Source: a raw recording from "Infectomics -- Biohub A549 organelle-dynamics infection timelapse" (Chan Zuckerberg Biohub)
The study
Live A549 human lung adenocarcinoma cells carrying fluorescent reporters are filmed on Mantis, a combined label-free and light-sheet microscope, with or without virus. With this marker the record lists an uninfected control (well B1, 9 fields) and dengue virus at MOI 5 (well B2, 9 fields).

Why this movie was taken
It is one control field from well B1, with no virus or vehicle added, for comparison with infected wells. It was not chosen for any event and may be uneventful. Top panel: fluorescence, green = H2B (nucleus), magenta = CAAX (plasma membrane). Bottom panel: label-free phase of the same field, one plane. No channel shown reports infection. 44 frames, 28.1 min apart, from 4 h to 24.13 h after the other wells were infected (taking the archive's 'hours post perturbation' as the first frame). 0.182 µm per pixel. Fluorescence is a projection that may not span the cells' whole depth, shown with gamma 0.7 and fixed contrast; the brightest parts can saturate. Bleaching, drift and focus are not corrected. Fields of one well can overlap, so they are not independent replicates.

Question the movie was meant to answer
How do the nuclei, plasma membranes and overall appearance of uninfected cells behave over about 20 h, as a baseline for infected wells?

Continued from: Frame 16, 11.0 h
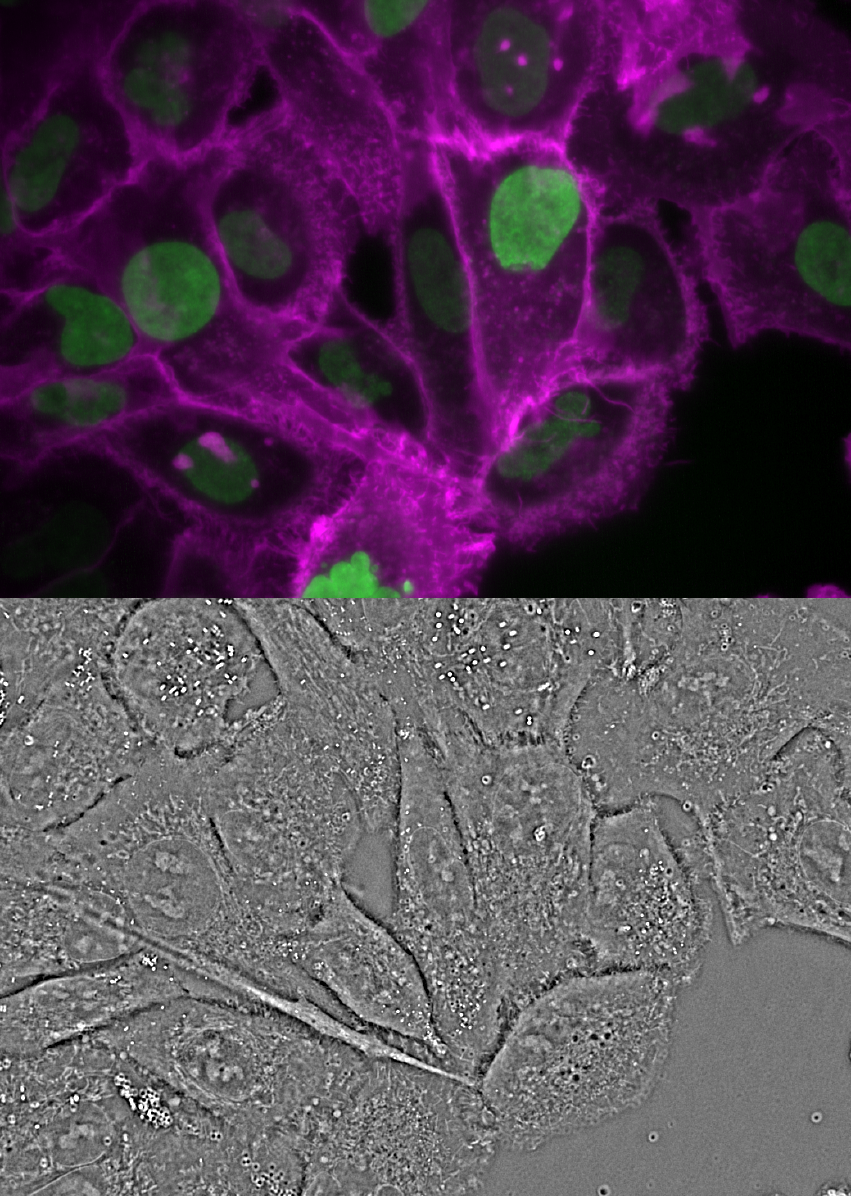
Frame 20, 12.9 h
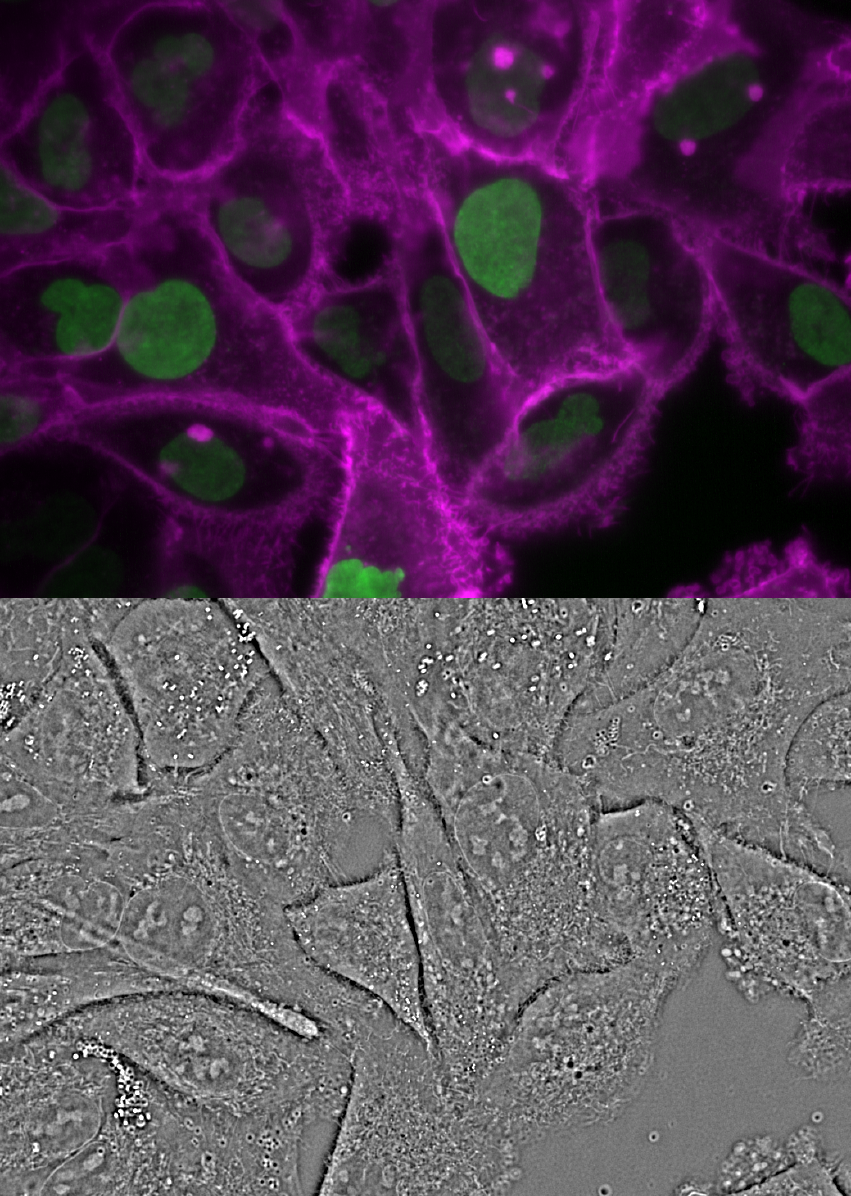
The invader has nearly stopped migrating and now keeps its place in the sheet. Its nucleus, flat along its lower edge at 11.0 h, rounds to an ovoid and shifts only about 7 µm, consistent with less resistance ahead. The right-hand cell closes its cleft with the right partner into one CAAX-rich border, while neighbours off the field send ruffled fronts onto the open substrate from 11.5 h, one reaching the right-hand cell by 12.9 h.

A long, phase-bright process lying across the lower-left cells holds its far tip until about 12.4 h, then shortens roughly 20 µm within 28 min to a blunt end. Slow loosening followed by quick recoil fits a tensed tail losing its attachment. The many-lobed cell below also draws in its left margin, opening a gap. The larger H2B piece beside its nucleus now joins it as a lobe, while a smaller speck stays apart.

In the upper-right cell, the two CAAX bodies round up and stay at the nuclear margin as the neighbour's sheet moves off; the nucleus keeps its smooth oval shape, so neither the bodies nor the sheet measurably deform it. No division or death is evident.

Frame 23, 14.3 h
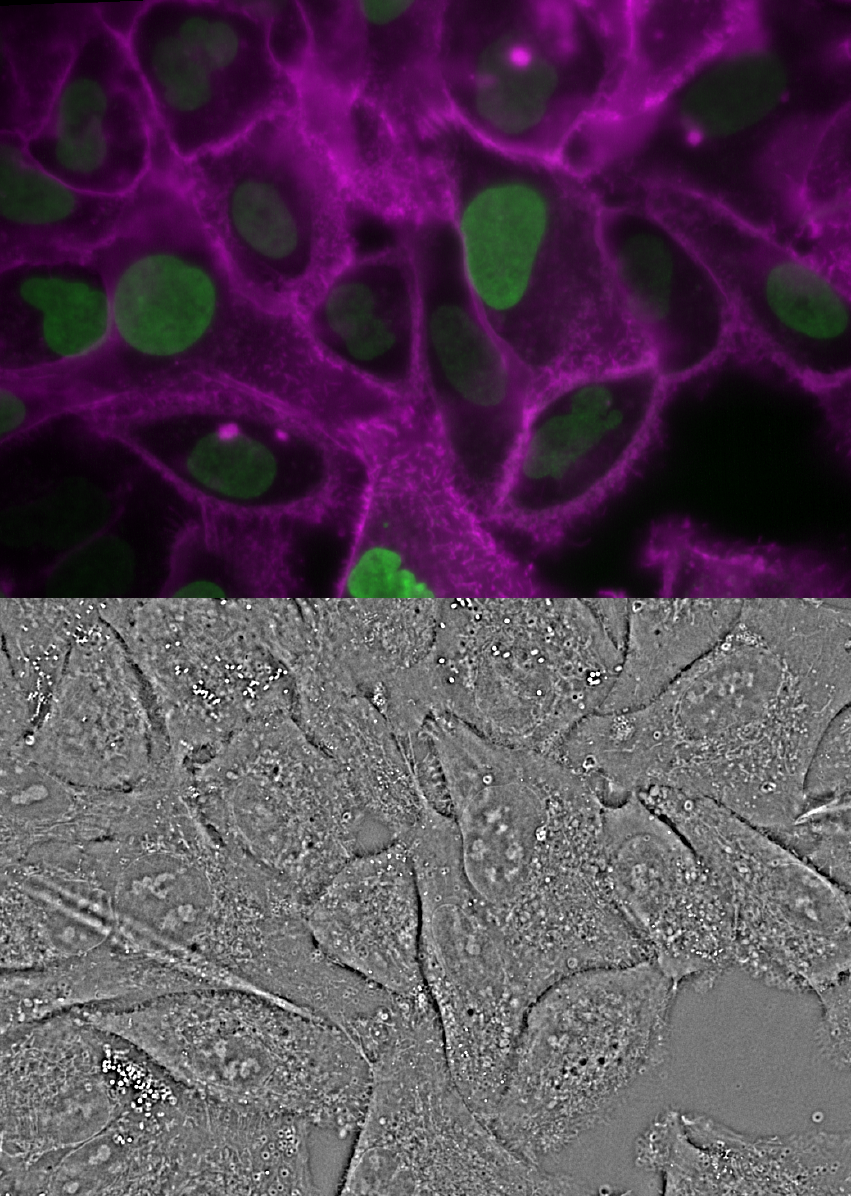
The sheet is trading loose edges for more compact cells while small gaps keep closing. The lobed-nucleus cell at the lower right draws in its spiky lamella and becomes lens-shaped, probably as contraction outpaces protrusion. Next to the open substrate, the ruffled front of a neighbour shrinks to a spike by 13.4 h, then spreads again by 14.3 h, so its advance stalled only temporarily. The right-hand cell extends along the right partner's upper edge, and neighbours narrow the central gap.

The invader's nucleus tapers into a pear shape by 13.4 h and stays so with little net travel, suggesting the cell still squeezes it after migration stops. The long process in the lower left regrows a thin tip several micrometres past its blunt end, so the 12.9 h recoil was not permanent.

CAAX bodies in the upper-middle cell fall from three to one dominant body, consistent with fusion or recycling, although slight defocus could hide small ones. No division or death is evident.

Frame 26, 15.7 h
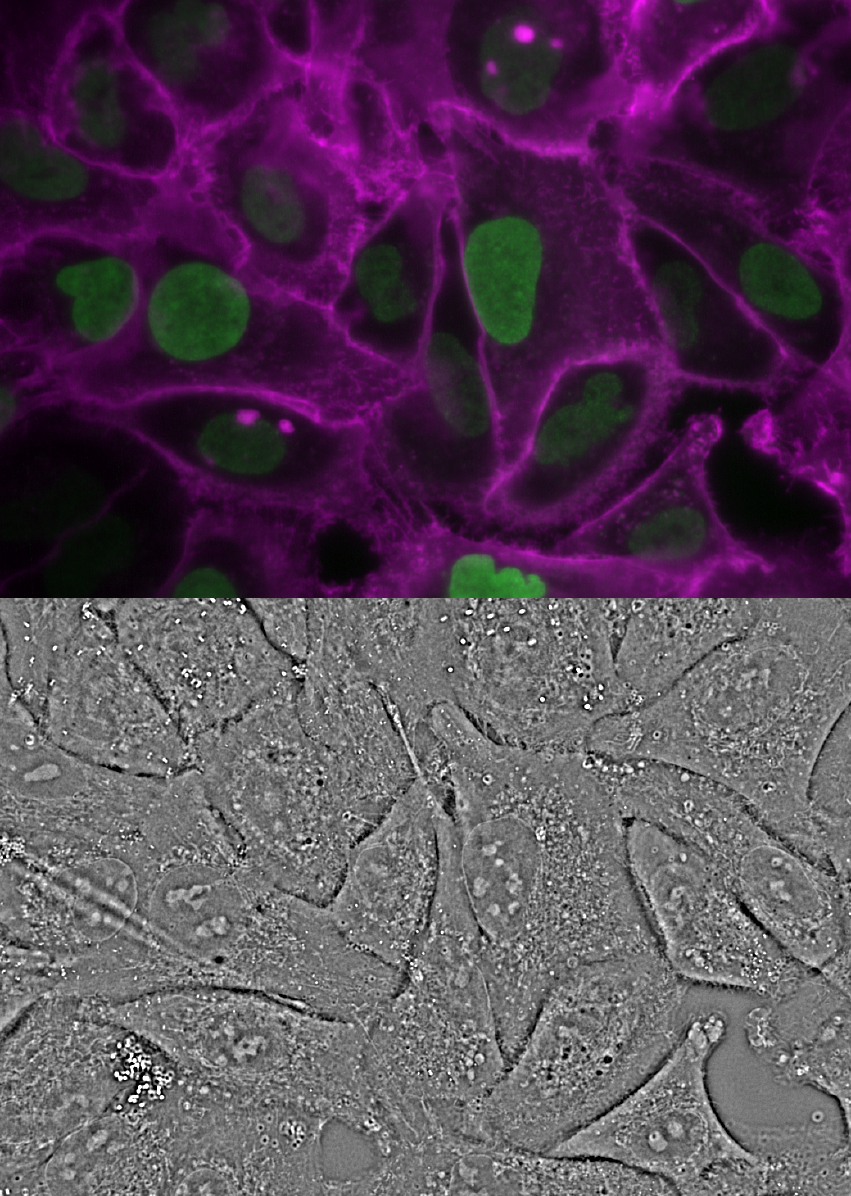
The neighbours at the lower edge are rearranging the sheet by migrating. The cell with the bright, many-lobed nucleus lets go of the tall, CAAX-rich extension it held between the lower cell and the left partner. That extension shrinks at 14.8 h and leaves a fan of retraction fibres by 15.2 h, while the nucleus moves steadily sideways by about 19 µm in 1.4 h. Persistent migration with contraction of the rear probably drives this, and the lobed nucleus evidently does not prevent it.

The ruffled neighbour beside the open substrate now brings its nucleus into view. Its blebby front becomes a narrow, ruffle-tipped arm that advances about 9 µm after 15.2 h, with the nucleus close behind, suggesting coupled protrusion and nuclear pulling. Another ruffled front approaches from the right, and together they leave little of the open area. The small central gap has shrunk to a pore but is not sealed.

The long process at the lower left shortens again, so its regrowth did not hold. The upper-middle cell again shows three CAAX bodies, so the drop to one was temporary or partly due to focus. No division or death is evident.

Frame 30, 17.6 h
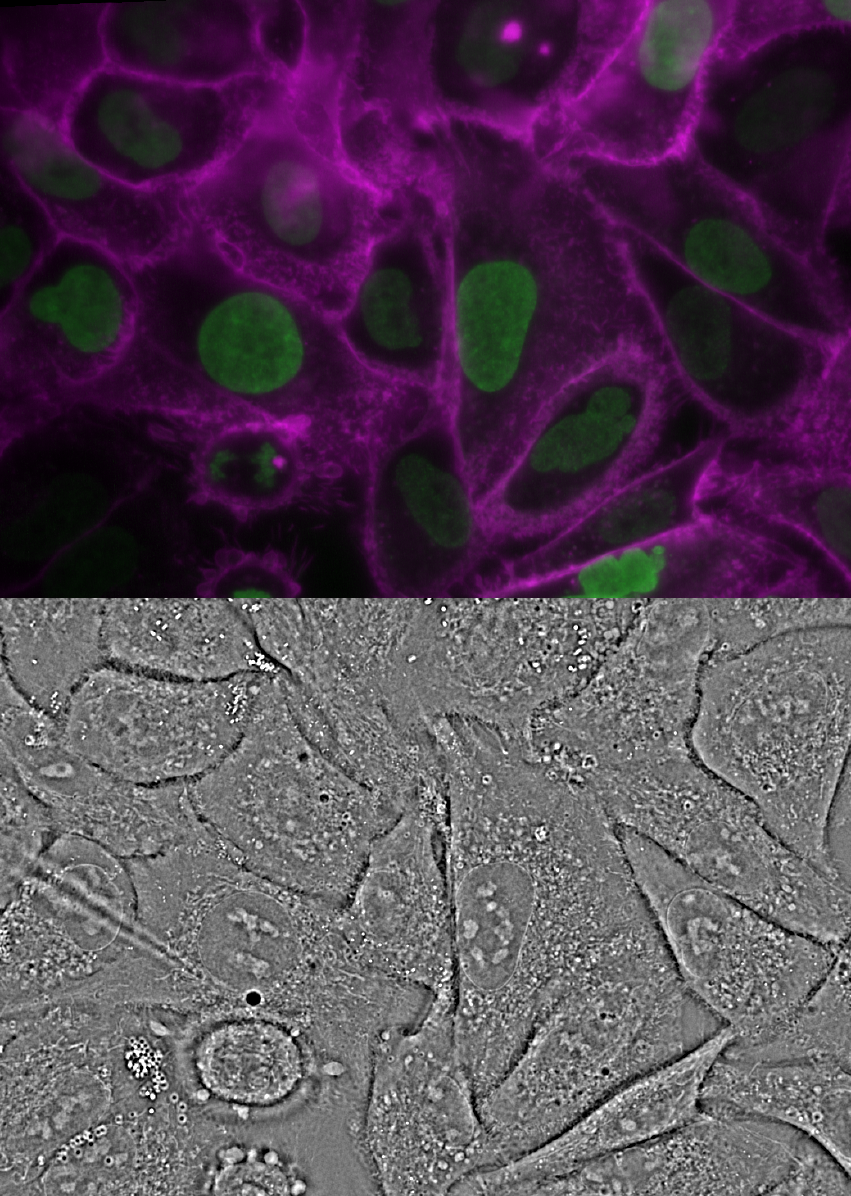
The lower cell has entered mitosis and reached anaphase, the second division event followed in this field. It is still flat with an intact interphase nucleus at 16.6 h. By 17.1 h it has contracted to a lens, and its H2B has condensed into ragged prometaphase clumps. By 17.6 h it is round, with two separate chromosome masses about 8 µm apart, so alignment and sister separation began within this one interval. Actomyosin contraction and osmotic swelling probably drive the rounding, which exposes substrate and leaves CAAX-rich retraction fibres. At least one CAAX body persists beside one chromosome mass. The neighbour below rounds at the same time and by 17.6 h blebs around a compact, bright H2B bar, which fits mitotic exit better than death; blebbing is common as the cortex is remodelled at anaphase.

On the right, the neighbour's lamella covers most of the open substrate by 16.6 h, while the triangular cell withdraws its ruffled arm and narrows. The many-lobed nucleus advances another 23 µm or so, confirming persistent migration. The left partner, slender beside the invader, moves its nucleus about 21 µm downward, starting before its neighbours round, so the space they vacate did not initiate it.

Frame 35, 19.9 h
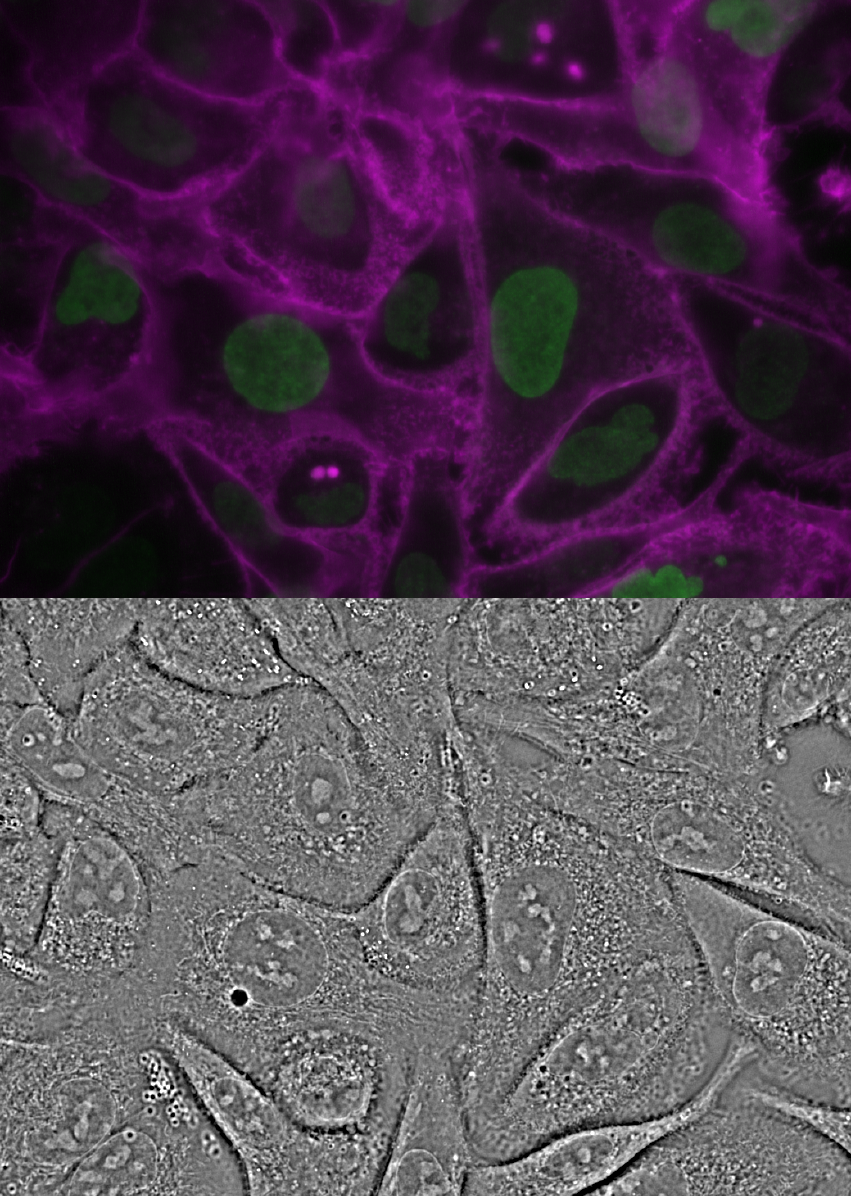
The lower cell has completed mitosis, and other cells are following. By 18.0 h two CAAX-bounded daughters lie side by side. They re-spread unequally: the left becomes a spindle-shaped interphase cell by 19.0 h, while the right remains ovoid at 19.9 h. The visible CAAX bodies go only to the right daughter, one at first and two from 18.5 h, suggesting uneven inheritance of a large compartment. The neighbour below shows a smooth nucleus at 18.0 h and flattens, confirming mitotic exit.

At the left edge, a nucleus condenses into threads at 18.5 h, consistent with prophase, and the cell is round with compact chromosomes at 19.0 h. At the upper right, another cell rounds by 19.0 h with its H2B in a metaphase-like plate. It re-spreads by 19.9 h around a small, smooth nucleus, so it has left mitosis and probably divided. A CAAX-rich ruffle then reaches the substrate its rounding exposed, probably a neighbour's advancing tip.

The many-lobed nucleus slows after 18.0 h. In the same cell an H2B piece about 2 µm wide lies some 10 µm from it and stays separate, favouring a micronucleus. The long lower-left process has largely withdrawn from the sheet by 18.5 h.

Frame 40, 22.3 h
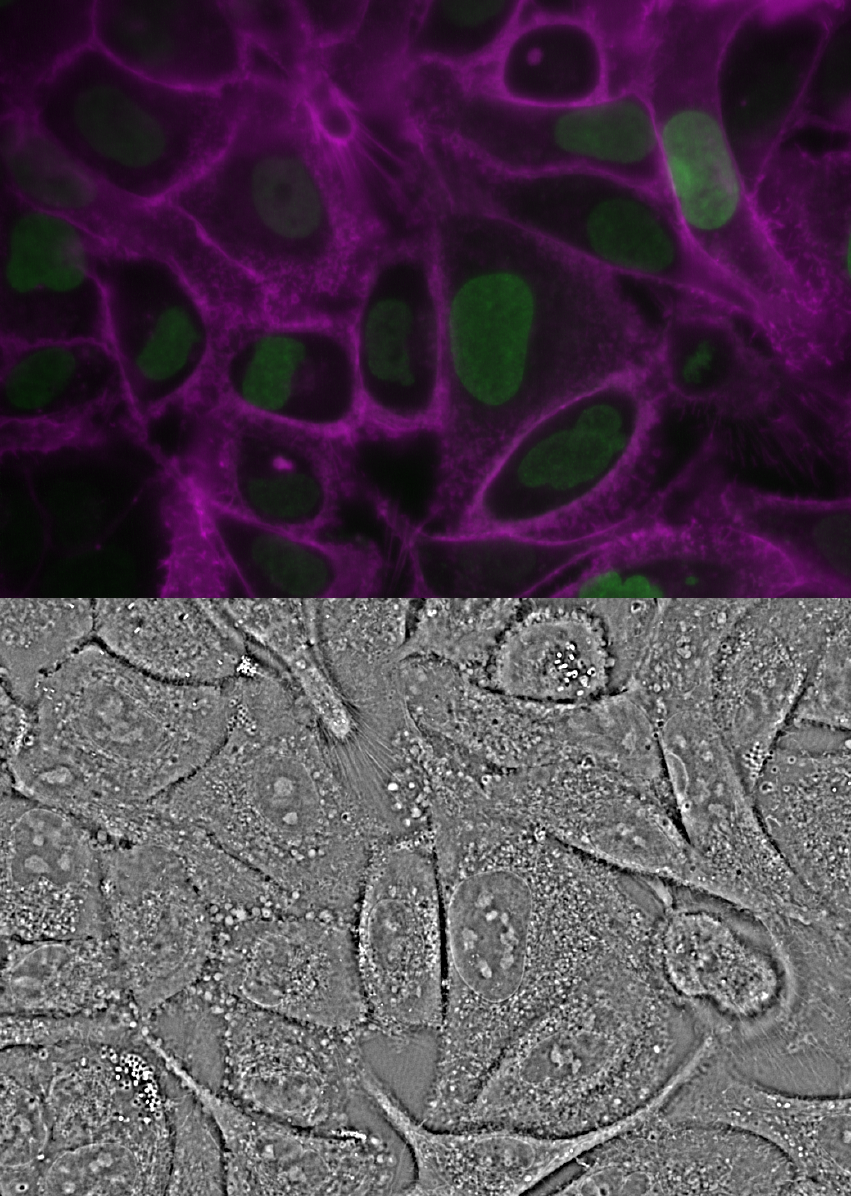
The sheet is going through a run of divisions, showing that uninfected cells keep cycling late in the recording. The broad cell with the round nucleus, above the two lower daughters, develops coarser H2B texture by 20.9 h, suggesting prophase. It is round with condensed chromosomes at 21.3 h, and two daughters with compact chromatin replace it by 21.8 h. Both have flattened by 22.3 h with smoother nuclei, resembling the first division's rapid exit. A dim cell at the lower left condenses its chromosomes at 20.4 h, separates them into two masses by 20.9 h and shows two daughters by 21.3 h. The left-edge cell has yielded two small nuclei by 20.4 h. The upper-middle cell with CAAX bodies also rounds at 20.4 h and probably divides, though its chromosomes are not seen.

The right partner of the original pair follows: at 21.8 h it contracts to a teardrop, with a few chromosomes off its main mass, as in prometaphase. By 22.3 h its pinched outline suggests cytokinesis, although only one chromatin mass is visible.

At the upper right, a migrating bright nucleus changes from lobed to a smooth outline, but the lobe may simply lie over the main body, since a brighter overlap remains. By 22.3 h, a central tail has retracted, leaving a fan of retraction fibres.

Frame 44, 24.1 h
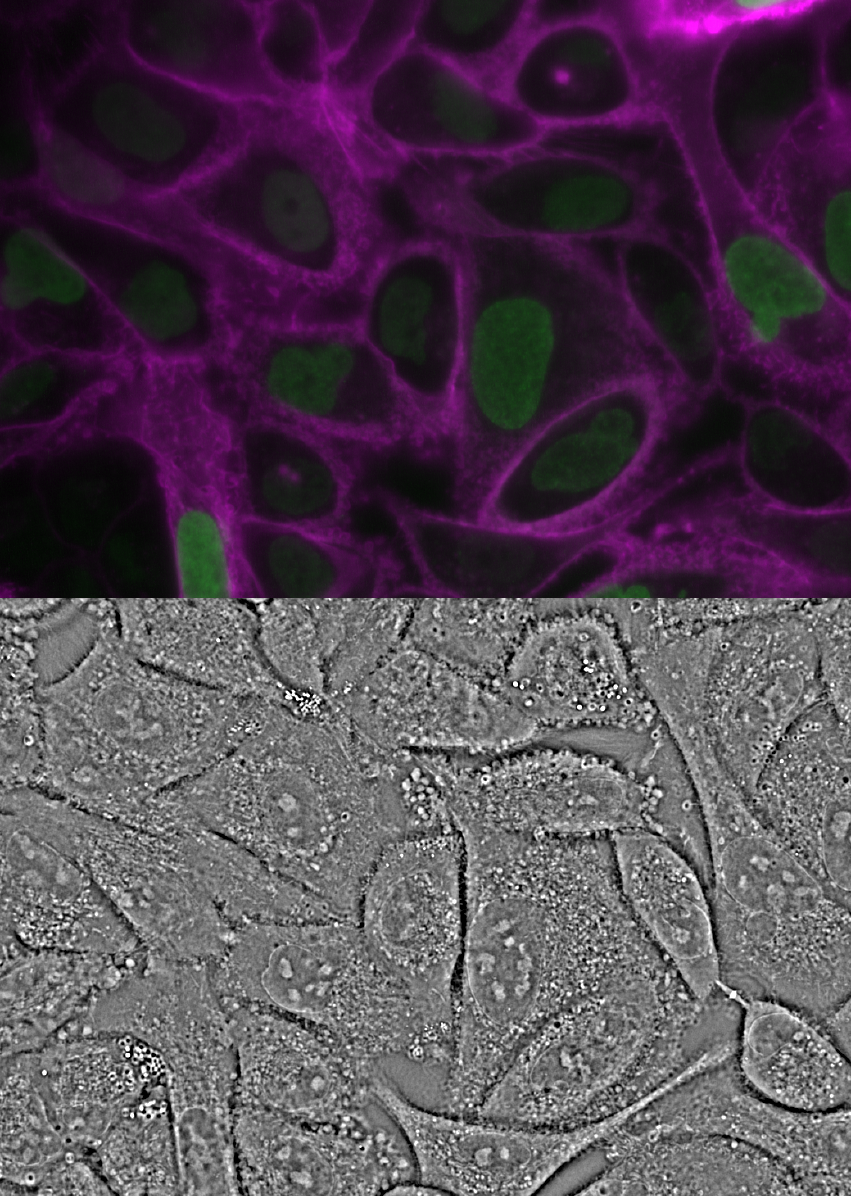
The right partner has completed cytokinesis. By 22.7 h two daughters lie apart, each with dim H2B, supporting the idea that one chromatin mass was outside the imaged depth at 22.3 h. One becomes a spindle; the other goes from round to ovoid. A thin phase-bright thread with a small knob still joins them at 24.1 h, probably a midbody bridge awaiting abscission. The stray chromosomes of prometaphase leave no distinct micronucleus in view.

The broad cell's daughters move apart, and distinct nucleoli reappear in phase in the right one while its nucleus becomes lobed within about an hour of division, as the first division's daughter did.

Migration continues. The bright upper-right nucleus advances about 25 µm and carries a small lobe at its leading end from 22.7 h, so its smooth outline was temporary. At the lower left, a CAAX-rich sheet wedges between neighbours; its elongated nucleus enters at 23.2 h and then slows.

No clear death is evident: this uninfected baseline includes repeated division, migration, nuclear lobing that can arise soon after mitosis, and CAAX bodies.

